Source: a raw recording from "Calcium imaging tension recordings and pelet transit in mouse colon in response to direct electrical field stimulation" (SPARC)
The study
The authors stimulate excised adult mouse colon electrically and record tension, pellet transit and calcium to determine how direct stimulation affects motility. The emptied colon is kept in a dish perfused with oxygenated Krebs-Ringer solution at 35 degrees.

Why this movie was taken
It is one of many calcium recordings from middle colon, covering cholinergic neurons, nitrergic neurons and interstitial cells of Cajal in separate mice. Here cholinergic myenteric neurons express the calcium sensor GCaMP6f (ChAT-GCaMP6f; grey, brighter when calcium rises). The proximal colon is stimulated at 20 Hz for 10 s while the middle colon is filmed. The file name suggests a male aged 90 days and a 20x objective. Single widefield view, gamma 0.8, one fixed contrast. The 479 frames are each the mean of 5, about 0.3 s apart, for about 143 s, if 0.060 in the name means seconds per raw frame. The scale is uncertain and this file name gives no stimulus onset. Averaging blurs fast events; movement, focus changes and bleaching are uncorrected, so brightness changes need not be calcium. The recording was not chosen for its content and may be uneventful.

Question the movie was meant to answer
Does calcium in cholinergic neurons of the middle colon change when the proximal colon is stimulated, and if so, when and in which cells?

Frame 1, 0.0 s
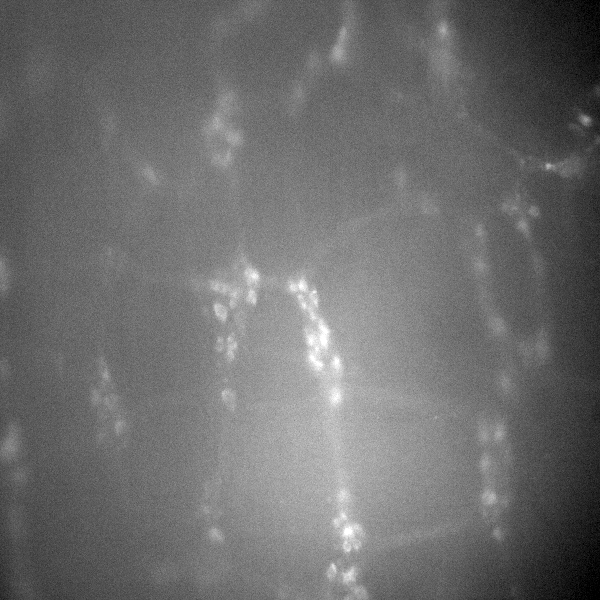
The cholinergic neurons here belong to the myenteric plexus, the network between the colon's longitudinal and circular muscle. They sit in narrow, elongated ganglia, seen as chains of bright cell bodies, linked by faint internodal strands that carry bundled axons. In mouse colon, ganglia usually lie along the circular muscle, so these chains probably run around the gut, though the frame does not prove it.

From other work, cholinergic neurons include motor neurons that release acetylcholine to contract muscle, and interneurons and sensory neurons that relay signals along and around the gut. Firing opens voltage-gated calcium channels, and GCaMP6f reports the resulting calcium rise. Stimulating the proximal colon tests whether activity travels into this middle segment, through descending interneurons or indirectly, as when contraction stretches the wall and excites mechanosensitive neurons.

One frame sets a baseline but cannot show who is firing. The two central ganglia are brightest, and several somata look like rings with dim centres, as expected when the sensor is largely kept out of the nucleus. Neighbouring ganglia are dimmer and blurred, partly because the tissue is not flat, so brightness mixes resting calcium, sensor expression and focus. Only later changes within the same cells can reveal a response.

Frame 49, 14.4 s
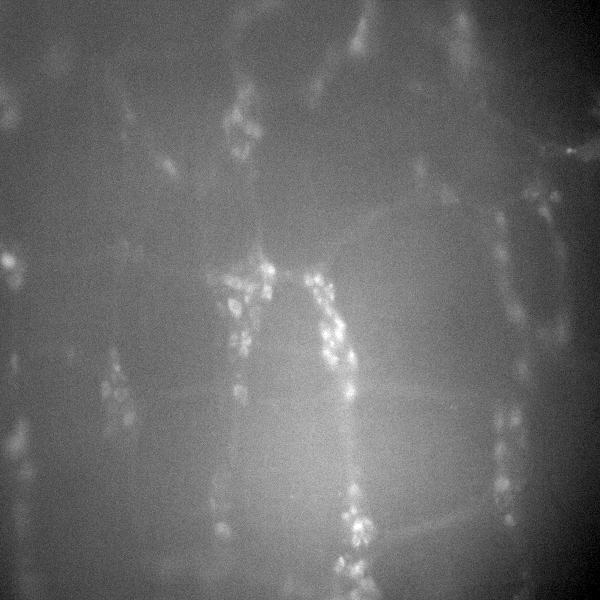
Two cholinergic neurons fire briefly near 10 s while the gut wall sways. A large soma at the edge of the lower ganglion turns from a ring into a uniformly bright body at 10.2 s, holds for about 2 s and is a ring again by 13 s. One soma in the upper ganglion flashes between 9.9 and 10.8 s. Neighbours beside both stay unchanged and equally sharp, so calcium entry during short spike bursts explains this better than focus. The two lie in different ganglia with no visible relay, so their coincidence may be chance.

All the ganglia are carried sideways together by about one soma width, with slight rotation, while spacing between chains changes by only about 1%. Muscle contracting beyond the field, or passive drift, is likelier than local shortening. Near 2 s the wall tilts: the upper ganglion sharpens while the central chains blur, and this reverses within about 1 s, with a weaker tilt near 5 s. Such quick, reversible changes fit a small muscle twitch and make groups of cells seem to brighten or dim through focus alone.

One bright soma at the edge was carried into view, so it cannot be called activated. With stimulus onset unknown, this may simply be baseline activity.

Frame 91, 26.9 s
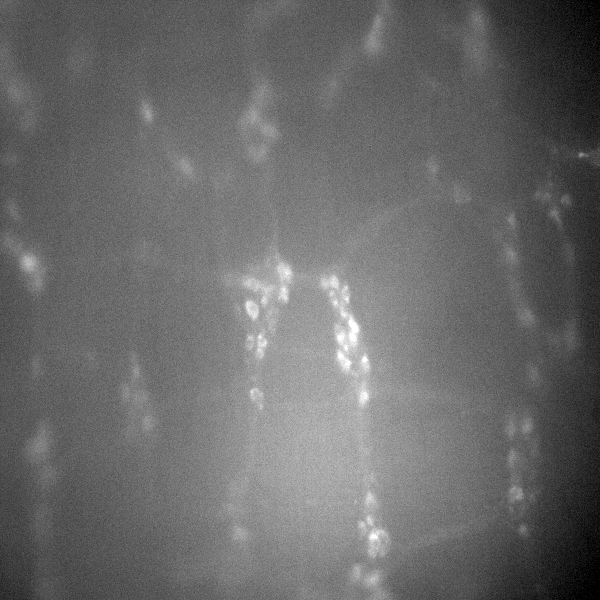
A cholinergic neuron in the sparse, blurred chain beside the upper ganglion fires a burst. Its soma is faint until about 25 s, rises at 25.4 s, peaks near 26.6 s and is already weakening by 26.9 s. Its nearest neighbour on the same strand does not brighten with it, and the adjacent ganglion stays blurred, so focus alone explains this poorly. The stepwise climb over about 1 s fits several spikes in succession, spontaneous or synaptically driven. In mouse colon, cholinergic myenteric neurons show spontaneous calcium transients driven by fast synaptic input (PMC8365335), so a lone burst needs no external stimulus.

The wall shifts mostly in the first 2 s, then creeps and largely holds. Neighbouring chains end slightly closer together, while distances along them grow by a similar one or two percent. If the chains run around the gut, mild longitudinal muscle shortening would fit, though tilt could mimic it.

The central neurons sharpen, and one in the brighter ganglion glows slightly more between about 25.7 and 26.9 s, possibly calcium, but there is no synchronous rise across ganglia. An isolated cell does not show that proximal stimulation has reached this segment.

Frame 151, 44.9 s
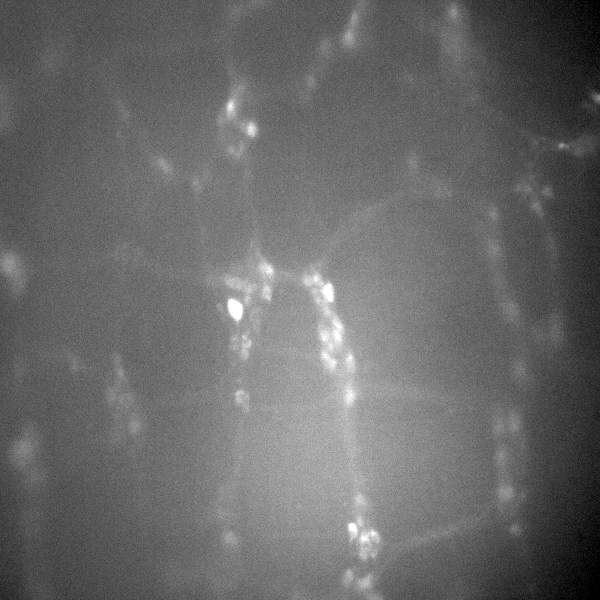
At about 36.8 s a subset of cholinergic neurons switches on together. Within roughly a second, calcium rises in at least seven somata: two at the connecting-strand end of one central ganglion, the large soma and a small neighbour in the central ganglion opposite, two in the upper ganglion, and a faint one at the far end of the sparse chain. Adjacent somata keep their rings and brightness, so selected cells are recruited, not a whole field brought into focus. In three other recordings of this protocol, from separate mice, cholinergic or nitrergic neurons also switch on together at about 37 s, so the proximal stimulus is the likely trigger, carried by axons running into this segment.

The cells then differ. The large soma stays uniformly bright through 44.9 s, while its small neighbour flickers and falls silent by 42.8 s. The lower ganglion joins late: its large edge soma is bright from 41.0 to about 45 s, and a small one from 42.5 s. Prolonged spiking through fast or slow synapses could explain the long rises.

Before this, firing was scattered: that edge soma at 29.0–30.8 s, an upper-ganglion cell flickering at 30.5–36 s, and one beside the arching strand at 34.7 s.

As the neurons switch on, the wall shifts only about half a soma width, mainly along the chains, and no earlier than the calcium. It slides further from about 42 s.

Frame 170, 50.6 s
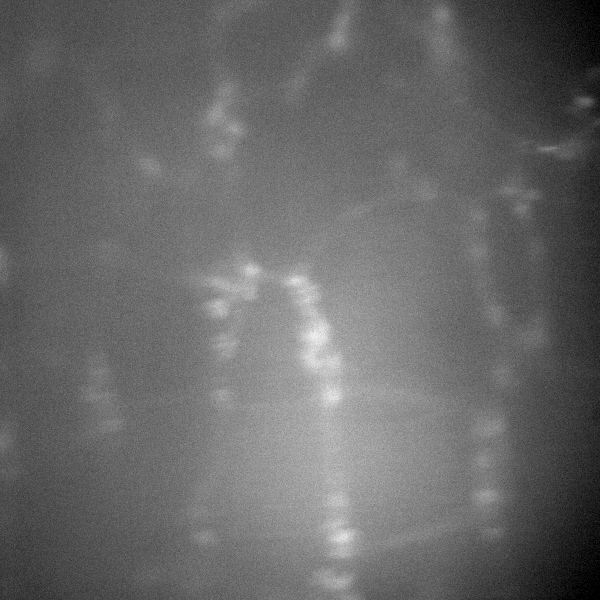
The shared episode of cholinergic firing stops, and about a second later the wall makes an abrupt movement. The small soma in the lower ganglion falls between 48.2 and 48.8 s. The two in the upper ganglion, the one at the tip of the central ganglion and the faint one in the sparse chain all fall between about 48.8 and 49.7 s. The large central soma follows, regaining a dim centre at 49.7 s after about 12 s of high calcium. Cells in separate ganglia ending together suggests that a common drive has stopped. The span is close to the 10 s stimulus train, allowing for slow calcium clearance and an uncertain clock, and neurons in sister recordings of this protocol also fall at about 49 s. Slight defocus may contribute in the upper ganglion.

The wall first slips sideways and back, then jolts at 50.6 s. Ganglia smear along the direction of travel, yet chain spacing barely changes at first, so contraction elsewhere probably drags this segment. Sister recordings also show strong movement shortly after the firing stops, so an evoked contraction arriving after the stimulus is plausible. Dimming at 50.6 s is mostly motion blur and cannot show further calcium decline.

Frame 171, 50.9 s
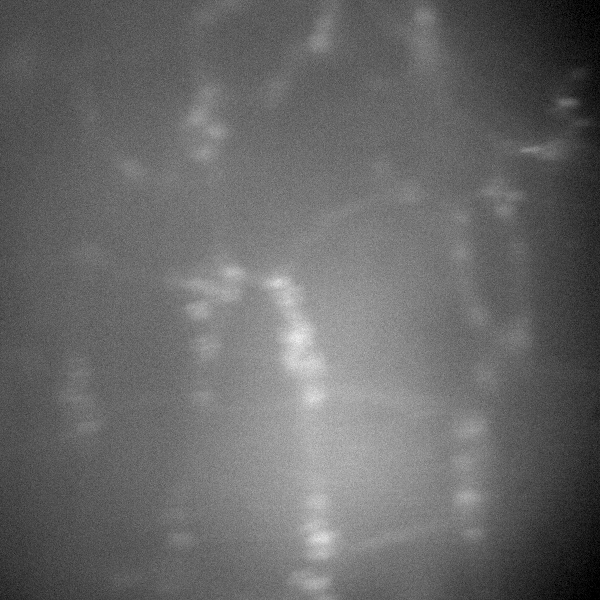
The middle colon is still being dragged by the movement that began at 50.6 s, while its cholinergic neurons show no new calcium response. In 0.3 s every ganglion travels about one soma width the same way, across the long axis of the chains. Spacing between chains stays almost constant, so this patch is being carried rather than shortening, which supports a contraction outside the field. If the chains run around the gut, the pull is along its length, as longitudinal muscle shortening elsewhere would produce. The frames cannot say which end is pulling, or whether proximal stimulation caused it.

The somata remain smeared along the direction of travel, so the large central soma's ring can no longer be judged. Its ganglion keeps the same pattern of brighter and dimmer cells, and no other ganglion lights up. A pull like this could excite mechanosensitive neurons, but any such response would have to be looked for once the wall slows.

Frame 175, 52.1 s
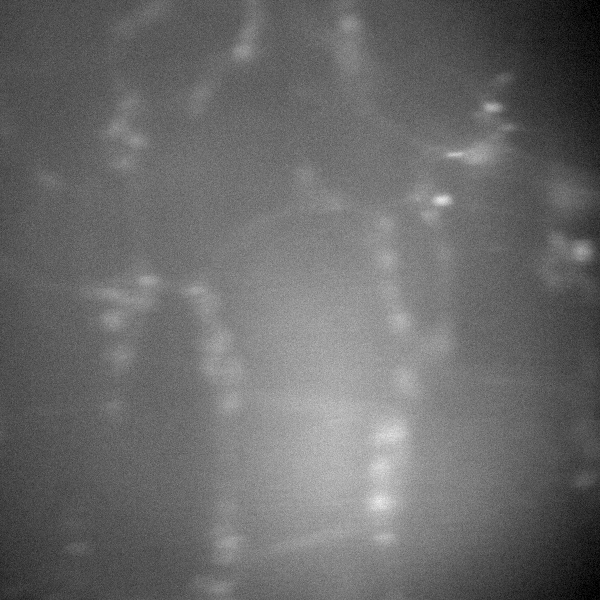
One cholinergic neuron switches on while the wall is still being pulled. It lies in the small ganglion where two strands meet, and between 51.5 and 51.8 s it goes from barely distinct to the brightest soma there, staying bright at 52.1 s. Its immediate neighbours hardly change, so focus or uneven lighting explains this poorly. A jump within about 0.3 s fits a burst of spikes opening calcium channels. It comes about 1 s after the jolt. In mouse colon about 15% of myenteric neurons respond directly to rapid deformation (PMC3388088), so stretch, directly sensed or relayed by synapses, is a plausible trigger, but one cell cannot separate that from descending input or spontaneous firing.

The segment travels roughly six soma widths further in the same direction, fastest near 51.5 s. The central chains end about 5% further apart, with smaller changes elsewhere, so contraction outside the field is now stretching this patch as well as dragging it, probably along the gut if the chains run around it. The central ganglia dim together and the lower ganglion beside them brightens together as they move through uneven illumination; neither shift is evidence of firing. A bright soma entering at the edge has no baseline to compare.

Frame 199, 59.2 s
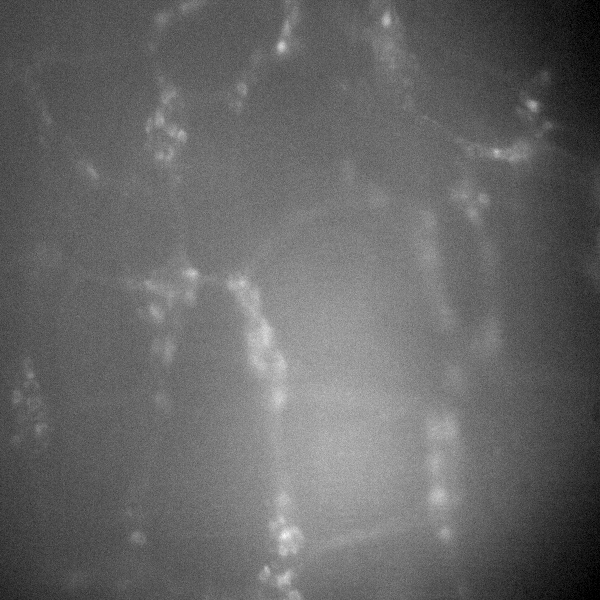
The pull on this segment ends and reverses, while the neuron that had just switched on falls quiet. In the small ganglion where two strands meet, that soma is already dimmer at 53.3 s and matches its neighbours by 54.4 s, even though the cells around it sharpen. Focus would have done the opposite, so this supports a brief calcium transient of about 2 s, probably a short burst rather than prolonged firing.

The wall travels about three soma widths further until about 54 s, then drifts back about six by 59.2 s. The chains keep spreading even as the return begins: at about 56.6 s they lie 7–10% further apart than before the pull, and at 59.2 s still 5–8%. The patch is therefore stretched across its chains, and the outside contraction is probably relaxing while the wall recoils slowly. The return is slower than the jolt and brings slight rotation and tilt: one central flank sharpens while the other blurs and dims, so neither change implies firing.

A spot in the strand-like ganglion fades after 58.0 s without obvious defocus, possibly calcium falling. The edge soma stays bright until it is carried out of view. Despite this stretch, no synchronous response appears.

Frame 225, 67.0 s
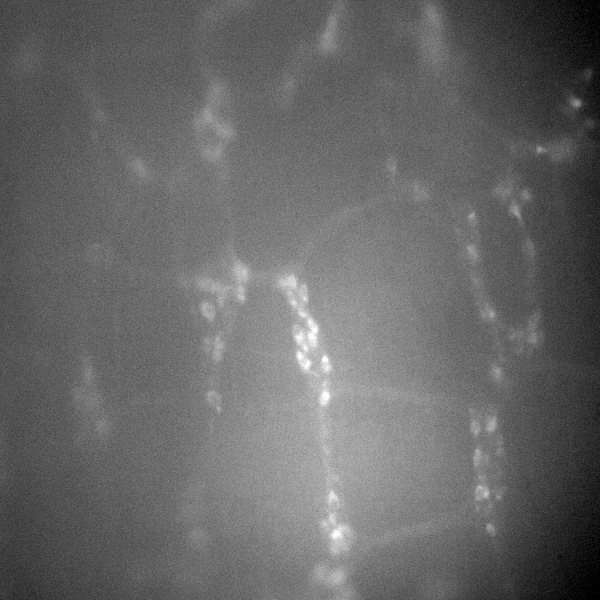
The wall keeps recoiling, and the cholinergic neurons show no convincing new calcium response. Every ganglion drifts about four soma widths across the long axis of the chains, slowing as it goes, with no new jolt. The outermost chains end about 3% closer together, while distances along the chains barely change. The earlier stretch is therefore being given back, as slow relaxation of muscle outside the field would allow, although mild active shortening here could add to it.

The central ganglia and those on their dimmer flank snap into focus by 60.4 s, so their somata suddenly look brighter as a group, then stay that way. The ganglia on the opposite flank blur more gradually, so tilt explains both changes and supports reading the earlier dimming as focus loss. The lone soma just below the central ganglion grows brighter through 67.0 s, but its neighbours sharpen too, so a calcium rise there is only possible. No wave of firing passes between ganglia.

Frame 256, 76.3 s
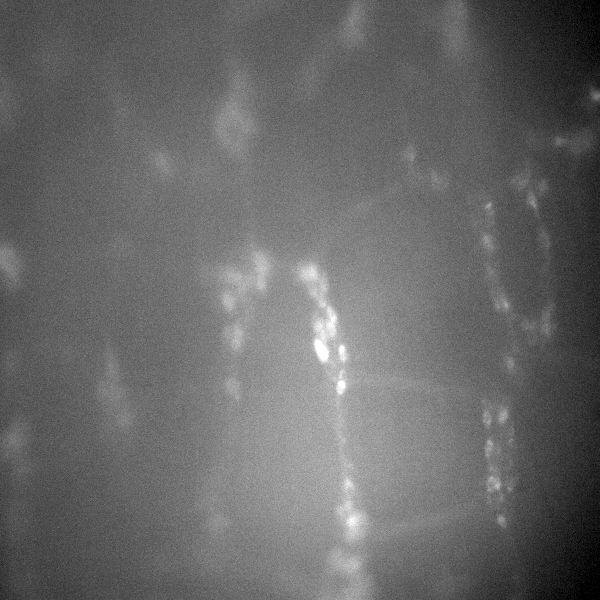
Cholinergic neurons in two neighbouring chains fire in close succession. One soma in the bright central ganglion rises at about 67.4 s. At 68.3 s three cells of the chain across from it follow within one frame: two in the lower ganglion and one on the looped strands above. Nearby somata stay ring-like and equally sharp, so calcium rose in selected cells. The three in the flanking chain decay within about 1.5 s, while the central one stays bright past 70 s and settles by about 71.8 s. Their tight coincidence suggests shared synaptic input, and strands bridge the two chains. A lag of nearly a second after the central cell is long for a single synapse, so chance or a common mechanical trigger is not excluded.

Two more neurons of the central ganglion then fire. One at its connecting-strand end is bright from 74.6 to about 76 s. A larger soma at its lower edge rises at 75.4 s and is strongest by 76.3 s, even though its ganglion is blurring, which again favours calcium.

The wall drifts smoothly, with no jolt before these events. Chains close up by about 3%, while lengths along them barely change: continuing recoil, mild longitudinal shortening or tilt. The firing has no shared beginning like that at 36.8 s, so ongoing network activity is the simpler reading.

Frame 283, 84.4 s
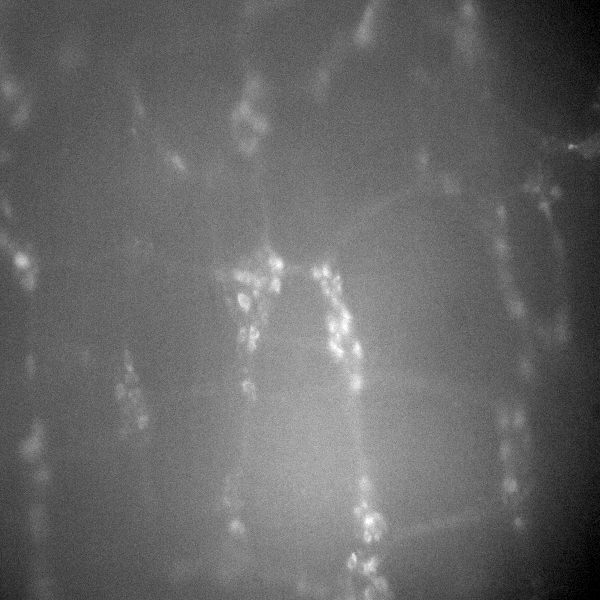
The large neuron at the edge of the central ganglion stops firing, which completes a calcium transient of about 4 s. Its soma is still uniformly bright at 77.8 s, partly regains a dim centre by 79.0 s while its neighbours stay sharp, and matches them by 80.2 s. Calcium clearance explains this better than focus, although that ganglion softens afterwards.

A second rise occurs in the ganglion below it on the same chain. The large soma at its edge brightens abruptly at 76.9 s, stays bright for about 1.5 s and is ring-like by 79.0 s even as the group sharpens. It is the same soma that flared at 10.2, 29.0 and 41.0 s, so this neuron fires in repeated bursts of a few seconds. Its burst begins about 1.5 s after its neighbour's, so shared drive along the connecting strand is possible, but its earlier bursts came without that neighbour, which favours independent spontaneous activity.

The wall creeps sideways with chain spacing almost unchanged, and tilts. Ganglia on the dimmer flank sharpen while those on the opposite flank blur, so their group-wide changes are not firing. After about 80 s no convincing new transient appears: activity remains brief and confined to few cells.

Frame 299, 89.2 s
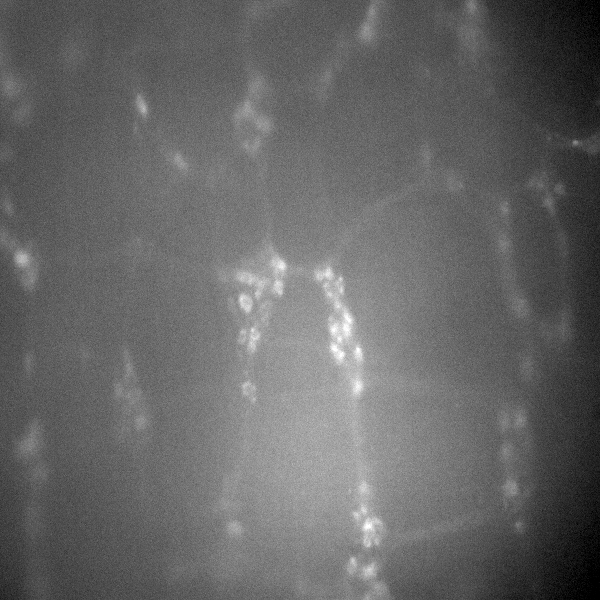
A cholinergic neuron in the sparse chain beside the upper ganglion starts to fire. Its soma is faint through 87.7 s, begins to stand out at 88.3 s and is clearly the brightest in its chain at 89.2 s. Its neighbour along the strand barely changes, and the nearby ganglia are softening, so calcium entry explains this better than focus. The cell's position suggests it may be the neuron that was active at 26.9 s. If so, it fires repeatedly, which would fit ongoing spontaneous or network activity as well as any effect of stimulation.

The wall is almost still, shifting by less than a soma width with chain spacing unchanged, so no visible pull precedes this rise. Synaptic or intrinsic drive therefore seems likelier than stretch, though undetected tension is possible. A gentle tilt sharpens the central somata while the flanking ganglion and the lower part of the central chain blur. These group-wide changes are not calcium responses, and no other ganglion clearly joins in.

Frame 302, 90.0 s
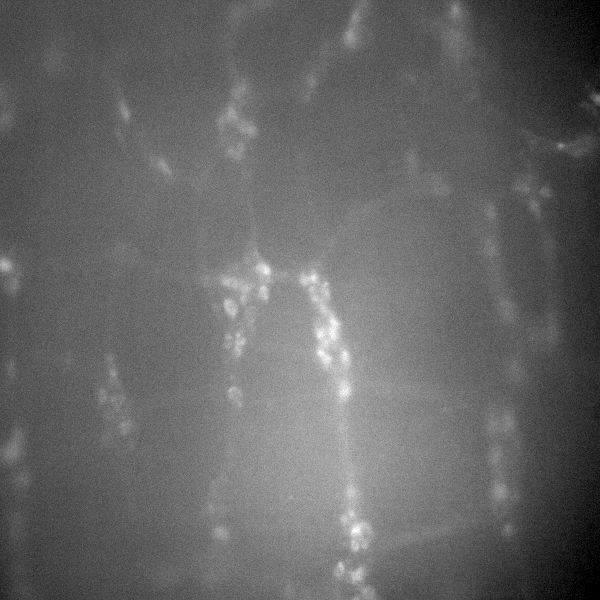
The gut wall is pulled again, and the cholinergic neuron that had just begun to fire is already fading. Every ganglion moves about one soma width the same way, mainly across the chains. The move starts after 89.2 s and is slightly slower by 90.0 s, far faster than the preceding creep. Chain spacing grows by only about 1%, so this patch is mostly dragged, probably by muscle contracting outside the field, although recoil is possible.

In the sparse chain, the active soma dims from 89.4 s and by 90.0 s is close to its neighbour on the strand, which holds its brightness. Falling calcium after a short burst fits best, though motion blur contributes. Its rise came before the pull, so stretch from this pull did not start it. A single cell firing first does not show that it drives muscle, and the firing at 68–77 s was followed by no jolt.

Central somata lose their ring-like look together at 89.4 s: blur, not shared firing. No new response is evident.

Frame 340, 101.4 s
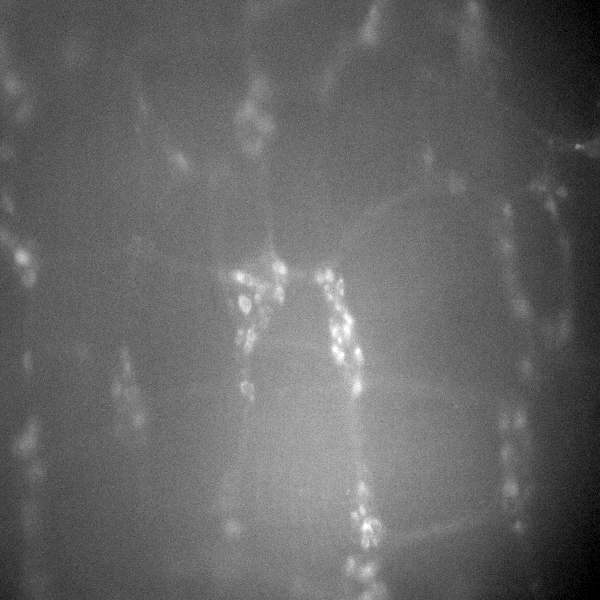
The brief pull dies away, the segment swings slowly to a new position, and cholinergic firing continues in single cells. The neuron of the sparse chain had not finished: it flashes again at 91.0 and 92.8 s, each time for less than a second, while its neighbour on the strand hardly changes. Its activity since 88 s is therefore a train of brief discharges, and it outlasts the pull that interrupted it. In the lower ganglion, the large edge soma brightens at 96.1 s, stays uniformly bright until about 97.9 s and is a ring again by 98.8 s, much as in its earlier bursts.

By 91.8 s the wall has moved less than another soma width. It then creeps by most of a soma width along the chains until about 95.5 s, slides about one soma width across them by 99 s, and nearly stops by 101.4 s. Chain spacing barely changes, but the patch rotates slightly, so slow relaxation or weak tone outside the field is likelier than local contraction.

A soma at the edge of the central ganglion stands out at 101.4 s, but neighbouring rings sharpen too, so calcium entry is only possible there. Tilt blurs the upper ganglion while sharpening the chains on the opposite flank. No shared response follows the pull, which argues against it strongly exciting the visible neurons.

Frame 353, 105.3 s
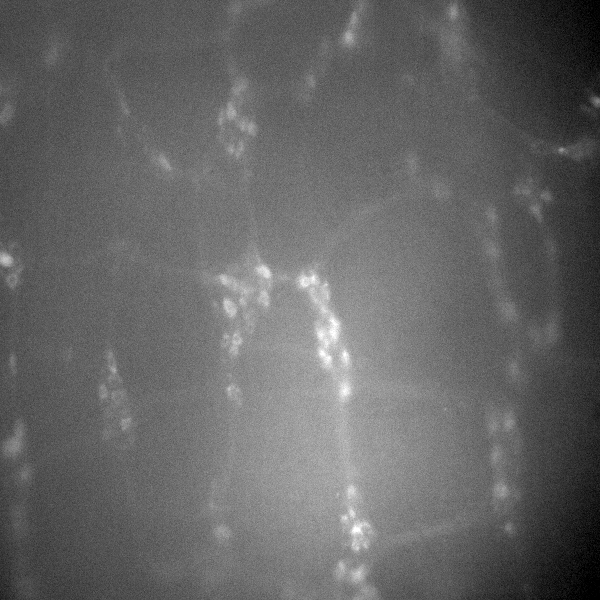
A new rise in calcium may be starting at the end of the central ganglion nearest the connecting strand. One or two cholinergic neurons there look modestly bright through 104.7 s, then stand out at 105.3 s while the rest of their ganglion softens. Focus alone explains that poorly, so a burst of firing is plausible, but a single frame cannot show whether it lasts.

The wall rests until about 102.6 s, then glides roughly one soma width across the chains. The upper part of the plexus travels further than the lower, so the segment rotates, while chain spacing changes by 1% or less. Weak muscle tone or relaxation outside the field fits better than contraction here. The possible firing follows this onset, so stretch, synaptic input or spontaneous activity could drive it.

Tilt brings the upper and dimmer-flank ganglia into focus, so their clearer somata are not a shared response. A bright soma carried in at the edge has no baseline.

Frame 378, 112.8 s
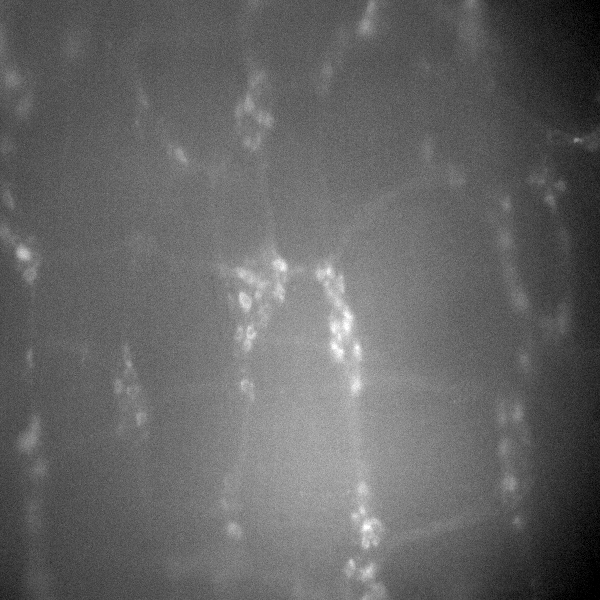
The possible calcium rise at the connecting-strand end of the central ganglion proves real but brief. One cholinergic neuron there is even brighter at 106.5 s, then dims by 107.7 s and matches its neighbours by 108.9 s, when the ganglion looks at least as sharp. Calcium being cleared after a short burst, rather than defocus, explains this. The ganglion across the strand does not brighten with it, so any synaptic relay was either selective or too weak to see.

The wall slips about half a soma width further until 106.5 s, then reverses and drifts smoothly back nearly two soma widths. Chain spacing changes by under 1%, and the upper part again moves further than the lower. Slow relaxation or recoil of muscle outside the field is likely.

Tilt sharpens the dimmer-flank ganglia into clear rings. No convincing new transient follows the reversal, and firing remains sparse, giving no sign of a coordinated proximal drive.

